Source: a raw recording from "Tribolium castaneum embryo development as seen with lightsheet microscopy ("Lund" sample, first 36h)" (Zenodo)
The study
The depositors filmed one developing red flour beetle (Tribolium castaneum) embryo for about a week by light-sheet microscopy, at variable time resolution, and shared the first 36 h as 3D stacks exported about every 5 min. No treatment or stimulus is recorded.

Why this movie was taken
It is a general record of development, not a test of a hypothesis. Grey shows fluorescently labelled nuclei (inferred from the images; probably nuclear GFP, line not named). It is a single view: each frame is a maximum projection of 71 planes 3 µm apart, apparently covering about half the egg, so depth is lost and the far side is not seen. The long axis is vertical; anterior and dorsal directions, age at start and temperature are unknown. Scale 0.79 µm per pixel (field 355 x 710 µm). There are 145 frames, nominally 15 min apart, but each is the nearest available stack and may be off by 5-10 min, so motion can look uneven. Seven frames are black (3.5, 8.75, 19.5, 23, 26.25, 27, 35.5 h). Contrast is fixed and log-like; haze subtraction can leave dark rims beside bright tissue. Drift and bleaching are uncorrected.

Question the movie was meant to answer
None is stated; one can ask how the number, arrangement, brightness and movement of nuclei, and the embryo's overall form, change over 36 h, if at all.

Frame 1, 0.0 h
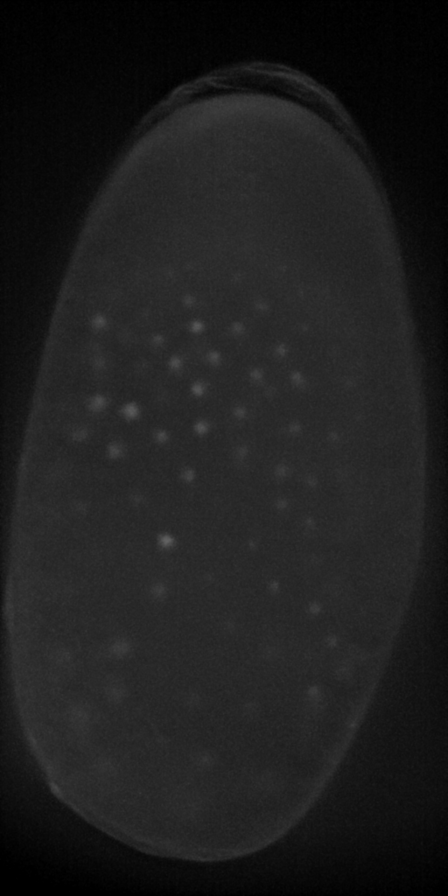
This is a *Tribolium* egg in syncytial cleavage: nuclei multiply in a shared, yolk-filled cytoplasm before they are partitioned into cells. In such embryos early nuclei divide nearly synchronously inside the yolk, each in its own island of cytoplasm (an energid), then move outward, while some nuclei usually stay behind to serve the yolk. In *Drosophila*, microtubule asters are thought to help space and carry them, together with flows driven by cortical contraction (PMC9259616); whether beetles do the same is not shown here. Nuclei reaching the surface keep dividing, and membranes enclose them as a blastoderm. That sheet then splits into an extraembryonic serosa and a germ rudiment, which gastrulates, sinks beneath its membranes and lengthens into a segmented germband. With labelled nuclei, the recording can follow division, spacing and tissue movement, though not cell borders or forces.

The embryo now has only a few dozen detectable nuclei, most tens of micrometres apart, with no continuous layer beneath the eggshell. They are densest in one half of the egg, short of the pole, and sparse and faint toward the other end. Sharper nuclei probably lie nearer the surface and blurred ones deeper in light-scattering yolk, so the energids may be partway outward, but the projection cannot confirm depth. Both polar regions look almost empty, suggesting that nuclei have not yet populated them. Which end is anterior remains unclear.

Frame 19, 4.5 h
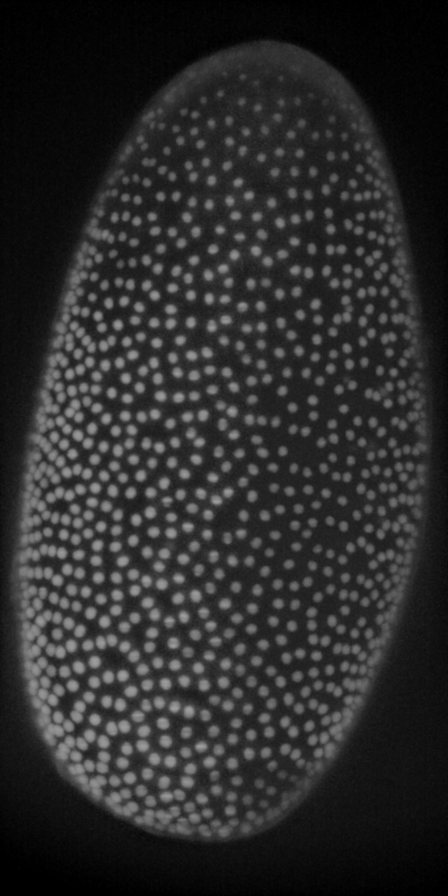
The energids have reached the surface and turned the periphery into a dense, nearly uniform blastoderm, multiplying there through repeated, coordinated mitoses. By 1.5 h sharp nuclei cover most of the visible surface, with the broader pole still sparse; by 3.0 h both poles are populated.

Nuclear signal fades across almost the whole egg near 0.8-1.0 and 2.2 h, then returns in more nuclei. This is probably the nuclear envelope opening at mitosis, letting a soluble nuclear reporter spill into the cytoplasm and be re-imported afterwards, rather than nuclei being lost. At least the last two mitoses sweep the egg as waves: at 1.8 and 2.0 h, and again at 3.8 and 4.0 h, a front separates a signal-free broad part from bright interphase nuclei toward the narrow pole. The first of these fronts crosses mid-egg at roughly 15 µm/min and the second at about 8 µm/min, so the wave probably slows, within the timing error of the frames. Nuclei re-form in the same order. By 4.5 h they are smaller and nearly twice as numerous as at 3.0 h, and are smallest and faintest at the narrow pole, as expected if that pole divided last. In other insect syncytia, Cdk1 activity spreading through shared cytoplasm times such waves. Whether membranes have begun enclosing these nuclei cannot be seen.

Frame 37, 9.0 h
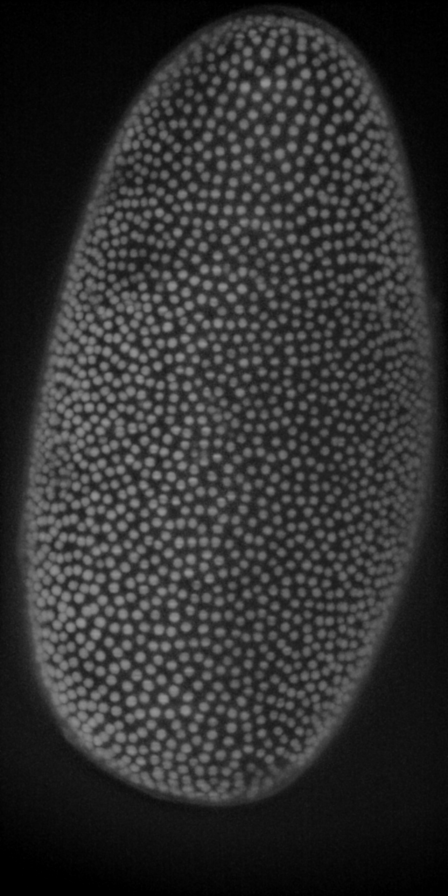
The blastoderm completes another round of mitosis, sweeping from the broad half toward the narrow pole, and then rests in interphase. Nuclei first swell slightly, from about 9.0 to 9.7 µm across, mostly before 5.5 h, as they import reporter and probably replicate DNA. Mitosis starts at 6.2 h on one flank of the broad end. At 6.8 h three states coexist: bright interphase nuclei in the narrow half, a signal-free mitotic band, and small re-forming nuclei on that same flank. By 7.5 h re-formation has advanced roughly 200 µm, about 5 µm/min, close to the speed of the entry front ahead of it. More, smaller nuclei emerge behind the band, confirming division and reporter release rather than nuclear loss; the narrow pole is the last to refill, by 8.2 h.

About 3 h separate this wave from the one near 3.8 h, twice the earlier spacing of about 1.5 h, and the front now travels more slowly. In *Drosophila*, similar slowing accompanies checkpoint activity and rising zygotic transcription; the cause here is unknown. The long-range front would fit neighbouring nuclei that remain coupled, although a graded local timer could draw the same pattern, and cellularization is not visible. From 8.2 to 9.0 h little changes, and no distinct serosa or germ rudiment has appeared.

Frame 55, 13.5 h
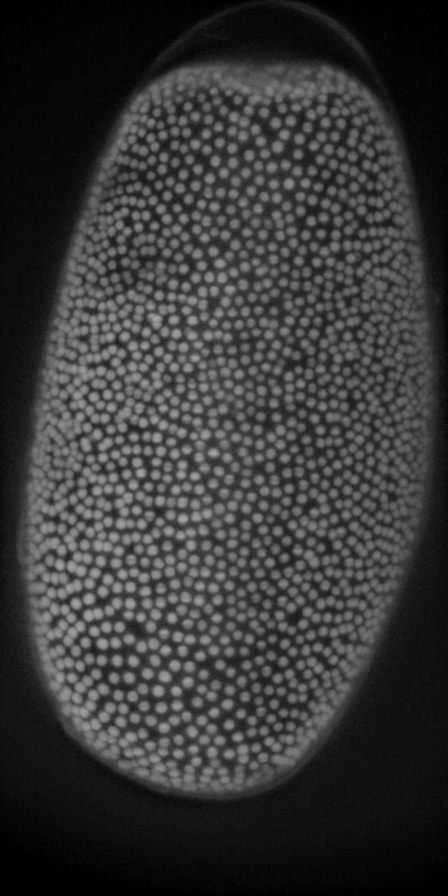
The blastoderm stops dividing as a wave and begins to change shape: the narrow pole peels away from the eggshell. The pole stays against the shell through 10.5 h, a gap first opens at about 10.8 h, the pole has flattened by 12.0 h, and by 13.5 h it lies about 50 µm below the shell with a shallow dip in its centre. The flanks and broad pole stay close to the shell, so this is local retraction rather than general shrinkage. Nuclei crowd at the flattened rim, although edge-on viewing exaggerates their density.

In other *Tribolium* embryos, the blastoderm retracts at the posterior pole, where a posterior plate and pit then form (PMC13569860), so the narrow pole is probably posterior. Actomyosin contraction could pull the sheet inward, but yolk contraction or fluid redistribution could also contribute.

Elsewhere, nuclei remain in interphase, with a steady count and no mitotic front. At mid-egg they keep their size, about 7.3 µm, and crowd very slightly, while toward the broad pole they become a little larger (7.4 to 7.8 µm) and farther apart. Those could be future serosa, yet no clear boundary separates them. This pause would suit cellularization, but membranes are unlabelled.

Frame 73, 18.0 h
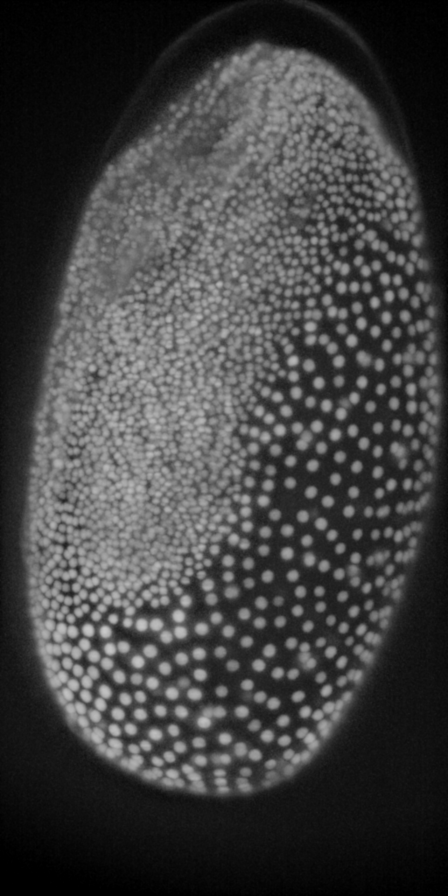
The blastoderm splits into two tissues: the germ rudiment divides and condenses while the future serosa skips this mitosis and spreads. Division resumes at 14.2-14.5 h in small scattered patches next to the broad-end cap, so the earlier stop was only a pause. By 15.0 h the patches join into a swath, which reaches mid-egg by about 15.2 h. A separate patch opens near the narrow pole by 15.5 h, and by 16.0 h mitosis extends to that pole, so it arises in several places rather than as one front. Smaller nuclei re-form behind, at about twice the earlier density in the rudiment. Interphase nuclei interspersed among dividing ones suggest looser coupling than in earlier waves.

From 16.5 to 18.0 h, the undivided nuclei move apart, their spacing in the broad-end cap rising from about 12 to 16 µm since 14.0 h, as rudiment nuclei pack together, sharpening an oblique boundary. Serosal flattening and rudiment contraction could both contribute, perhaps with some tissue rotation. Known *Tribolium* anatomy makes the broad pole anterior and the sparse flank probably dorsal. The serosa is non-proliferative in other embryos (PMC7645651) and its nuclei become polyploid (PMC4358341), so these nuclei probably enter endocycles.

Posteriorly, the flattened face tilts and deepens while its dorsal rim rises toward the pole, consistent with the primitive pit and early posterior amniotic fold at gastrulation onset. A lengthwise ridge along the ventral flank from about 15.8 to 17.2 h may mark the edge of the presumptive mesoderm, seen obliquely.

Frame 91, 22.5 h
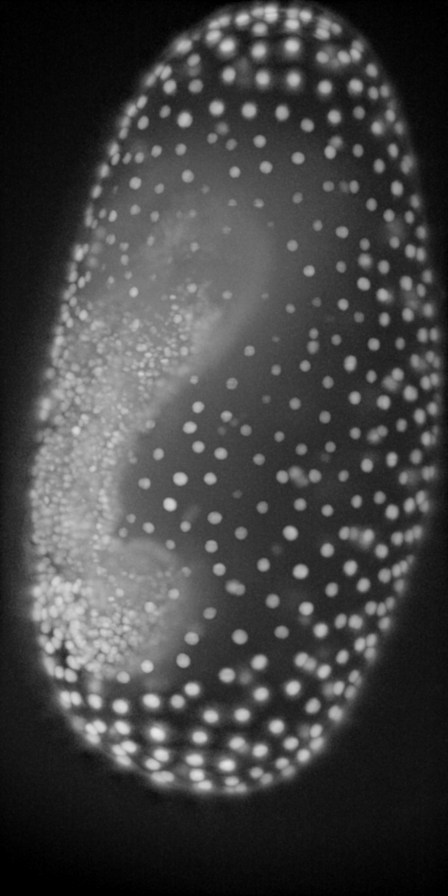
The embryo gastrulates and sinks beneath its membranes: the serosa spreads over the egg while the germ rudiment condenses into a curved germband. By 18.8 h the posterior pit has become a deep cleft, its dorsal rim hooked over as the posterior amniotic fold. Sparse serosal nuclei already cover the posterior pole by about 19.2 h, and by 20.2 h the fold's rim has advanced roughly 180 µm down the ventral flank, about 2 µm/min.

The germband's posterior end now lies blurred beneath serosal nuclei, probably deep in yolk. From 21.0 h the head region also rounds inward; its sharp ventral notch at 21.8 h is gone by 22.5 h, where nuclei crowd. This suggests the serosal window is closing, at the anterior-ventral site where it closes in other embryos (PMC13569860), though that face is seen edge-on. Elsewhere in *Tribolium*, serosal flattening, cell rearrangement and a contractile actomyosin rim drive closure (PMC7645651). Dorsal serosal nuclei enlarge slightly and separate, from about 15 to 23 µm apart, without visible division, fitting spreading and possible endocycling.

The posterior gap largely refills, so the earlier retraction was temporary, as it is in other embryos while the serosa expands.

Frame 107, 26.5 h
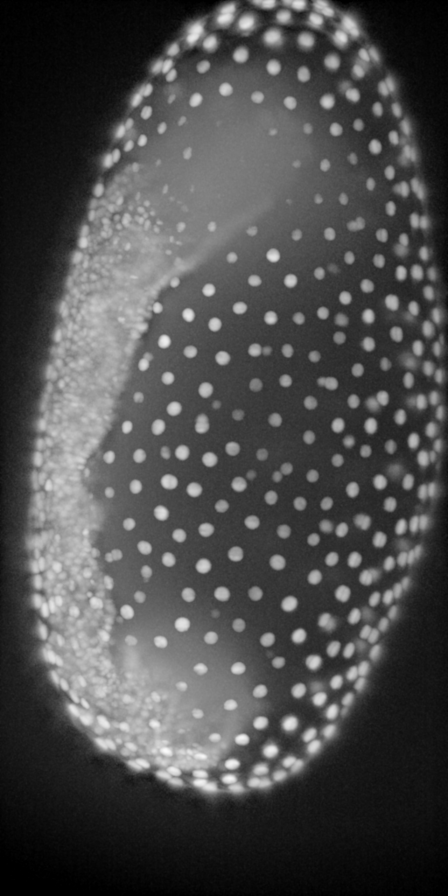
The germband elongates beneath the serosa, its two ends moving apart toward the poles. The head lobe advances about 70 µm anteriorly, most visibly from 22.5 to 24.5 h and again by 26.5 h, while the blurred, yolk-embedded posterior lobe extends about 80 µm the other way. Meanwhile the middle of the band narrows, from roughly 80-100 to 55-60 µm as seen here, leaving a notch in its dorsal-facing edge that is sharp by 24.0 h. Lengthening with narrowing suggests convergent extension. In other *Tribolium* embryos, mediolateral cell intercalation under Toll-receptor patterning is the main driver, and it also operates in the posterior segment-forming zone once thought to lengthen the band mainly by growth (PMC6047830). Rotation of the band toward edge-on view could exaggerate the narrowing; germbands do sometimes turn within the serosa (PMC13569860).

The crowded, large nuclei over the ventral head at 22.5 h disperse by about 24.5 h, and by 26.5 h spaced serosal nuclei line that flank outside the finer germband nuclei. This supports the earlier reading that the serosal window was closing; it is now probably sealed, though that face remains edge-on. Serosal nuclei show no mitotic wave. No clear segmental pattern is visible yet.

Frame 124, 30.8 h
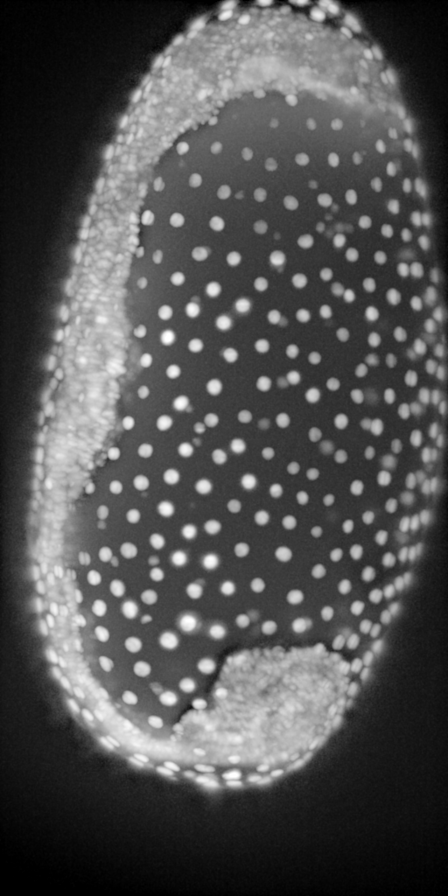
The germband now wraps around both ends of the yolk, and its lobes rise from deep yolk toward the surface. Posteriorly, the blurred lobe moves poleward and sharpens; by 30.0 h it forms a continuous arc over the pole to the dorsal flank. Its yolk-facing edge gains roughly 80 µm by 30.8 h, but not smoothly: after reaching a forward position at 29.0 h it falls back about 25 µm by 29.5 h, advances by 30.0 h, falls back about 20 µm by 30.5 h, and advances again by 30.8 h. Serosal nuclei stay put meanwhile, so the embryo itself is rocking inside its cover while it lengthens. Contraction of the yolk, amnion or embryo could drive this. Continued convergent extension and posterior growth probably account for the net advance along the curved eggshell, although straightening of the yolk-embedded lobe could contribute without new length.

The head lobe stays blurred until 28.5 h, then resolves into packed small nuclei; at 30.8 h it jumps about 24 µm farther from the anterior pole in step with the posterior arc and shows a crisp margin. It extends farther dorsally, while yolk opens between it and the trunk. The anterior trunk now looks very thin, probably partly because the band has turned edge-on.

Serosal nuclei remain widely spaced outside the embryo, with no mitotic wave, consistent with a sealed, non-dividing cover. Segments are still not clearly visible.

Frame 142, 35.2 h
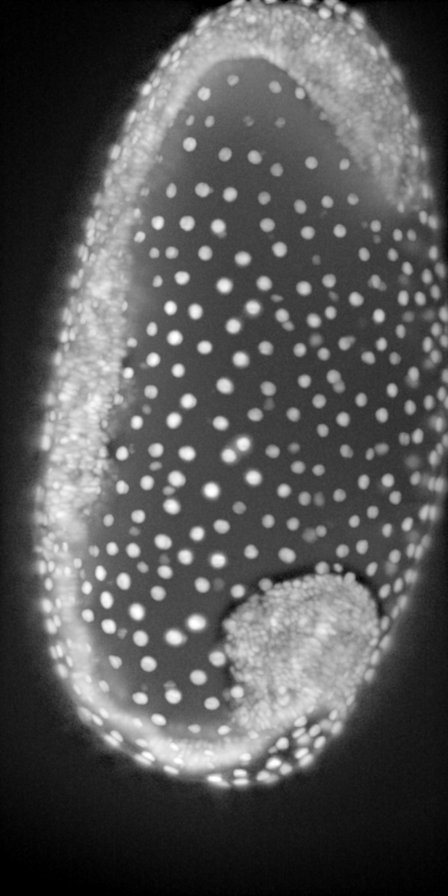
The germband keeps lengthening, so both ends now advance along the dorsal side toward each other, but it does so while rocking back and forth. The head lobe surges away from the anterior pole by about 25-40 µm and then recoils by about 10-30 µm, over and over: it stands forward at 31.5, 32.5, 33.2, 34.0 and 35.0 h and falls back in between, an apparent rhythm of roughly 0.75 h that 15-min sampling could alias. The band's inner edge at the posterior pole shifts with the same rhythm and largely in step. Serosal nuclei barely move, so the embryo is sliding beneath a nearly stationary serosa rather than the whole egg turning. Rhythmic contraction of the yolk, amnion or embryo could drive it; nuclei alone cannot tell.

Beneath the rocking there is a net gain: the head's forward positions creep about 75 µm from 30.8 to 35.0 h, and the posterior lobe travels about 80 µm down the dorsal flank while the band thins over the posterior pole and yolk fills in behind it. Continued cell intercalation and posterior growth are the likely drivers of this part.

The head lobe rounds up as its ventral corner draws in. Its outer margin leaves the shell briefly at 32.5 h and lastingly from about 33.2 h, exposing clustered serosal nuclei at the pole. Rotation or folding of the head lobe could contribute to its new outline. The serosa shows no mitotic wave. A lengthwise bright streak in the head from 33.5 h may be a fold, but no repeated segmental pattern is clear.

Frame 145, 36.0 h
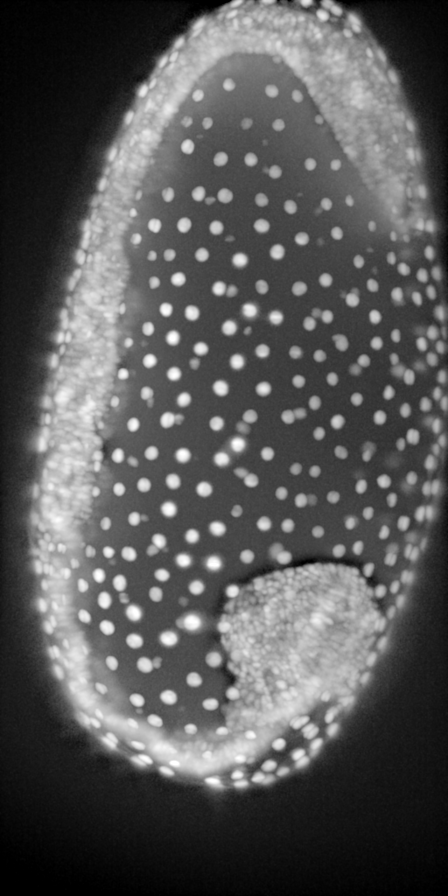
The germband still creeps around the yolk and goes through one more cycle of its rocking. The head lobe slides about 30 µm away from the anterior pole by 35.8 h, then recoils roughly 20 µm by 36.0 h. The band's yolk-facing edge at the posterior pole also shifts poleward and largely returns. Serosal nuclei barely move during the recoil, so the embryo is moving beneath its cover rather than the egg drifting. This fits the rhythm of about 0.75 h seen earlier, so a one-off disturbance is unlikely. Yolk contraction or fluid shifts, or rhythmic contraction of the amnion or embryo, could push it about; nuclei alone cannot tell.

The posterior tip retains a net gain of roughly 20 µm along the dorsal flank, consistent with continued elongation. An indentation behind the head lobe's ventral edge deepens and persists, and the trunk margin is gently scalloped. Early segments are possible, but no regular repeat is established. The serosa remains spaced, without a mitotic wave.

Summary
The *Tribolium* egg multiplies nuclei in shared cytoplasm, then sorts the surface sheet into a protective serosa and an embryo that folds beneath it. From a few dozen scattered energids at 0 h, nuclei populate both poles by 3.0 h and divide in coordinated mitoses. The reporter disperses and returns each time, and the last sweeping wave runs near 6.8 h. After a pause, the posterior pole retracts from about 10.8 h. Patchy division from 14.2-14.5 h makes the germ rudiment dense, while the future serosa skips it and spreads. Gastrulation follows: the posterior fold rises by 18.8 h and travels ventrally by 20.2 h, and the serosal window probably seals by 26.5 h. The germband then narrows and lengthens, probably mainly by convergent extension. It wraps both poles by 30.8 h, and its two ends approach each other dorsally by 36.0 h, rocking repeatedly beneath a still serosa from about 29 h. Membranes, forces and cell exchange remain unseen.

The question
The movie answers it clearly for arrangement and movement, and partly for number and brightness. Nuclei change from sparse energids (0.0 h) to a uniform blastoderm (9.0 h), then to two populations: spaced, large serosal nuclei and a packed germband (22.5 h). The germband sinks, elongates and curls around the yolk (22.5, 30.8 and 36.0 h), its late advance made of surges and partial recoils. Visible nuclei increase greatly through the blastoderm waves, but overlap and the hidden half of the egg prevent total counts. Brightness cycles with mitosis (0.8, 2.2, 3.8 and 6.8 h). Its later rise mixes reporter accumulation, nuclear packing, possible ploidy and depth, so it does not measure DNA. One embryo cannot show variability, and no regular segmental pattern is established.

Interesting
1. Mitotic coordination loosens as fates diverge. The fronts near 2.0, 3.8 and 6.8 h sweep the sheet, apparently ever more slowly (roughly 15, 8 and 5 µm/min), whereas the division from 14.2-14.5 h starts in several patches and bypasses the serosa. This could reflect cellularization plus fate-specific cell-cycle control. The change is clear, its cause uncertain. Image a membrane marker with a Cdk1 sensor, and repeat after *zerknüllt1* RNAi, which removes serosal fate.

2. The germband rocks inside a still serosa. From about 29 h the posterior arc, and from about 30 h the head lobe, surge and recoil by 10-40 µm roughly every 0.75 h, largely in step, while serosal nuclei barely move. The repeated motion is well supported; its true period could be shorter, since frames are 15 min apart, and its cause (yolk, amnion or embryonic contraction) is open. Contraction waves are known in the beetle's extraembryonic membranes, but much later, before they rupture (PMC12538966). Film every few seconds with myosin and membrane markers, and cut the amnion or yolk connections by laser.

3. Some serosal nuclei near the head stay brighter than their neighbours, in nearly the same places, at 30.8 and 36.0 h. They might differ in endocycle stage, ploidy or reporter expression, though depth could contribute. Confidence is moderate that the difference persists and low on its cause. Measure nuclear volume and DNA content in 3D, with EdU labelling for replication.

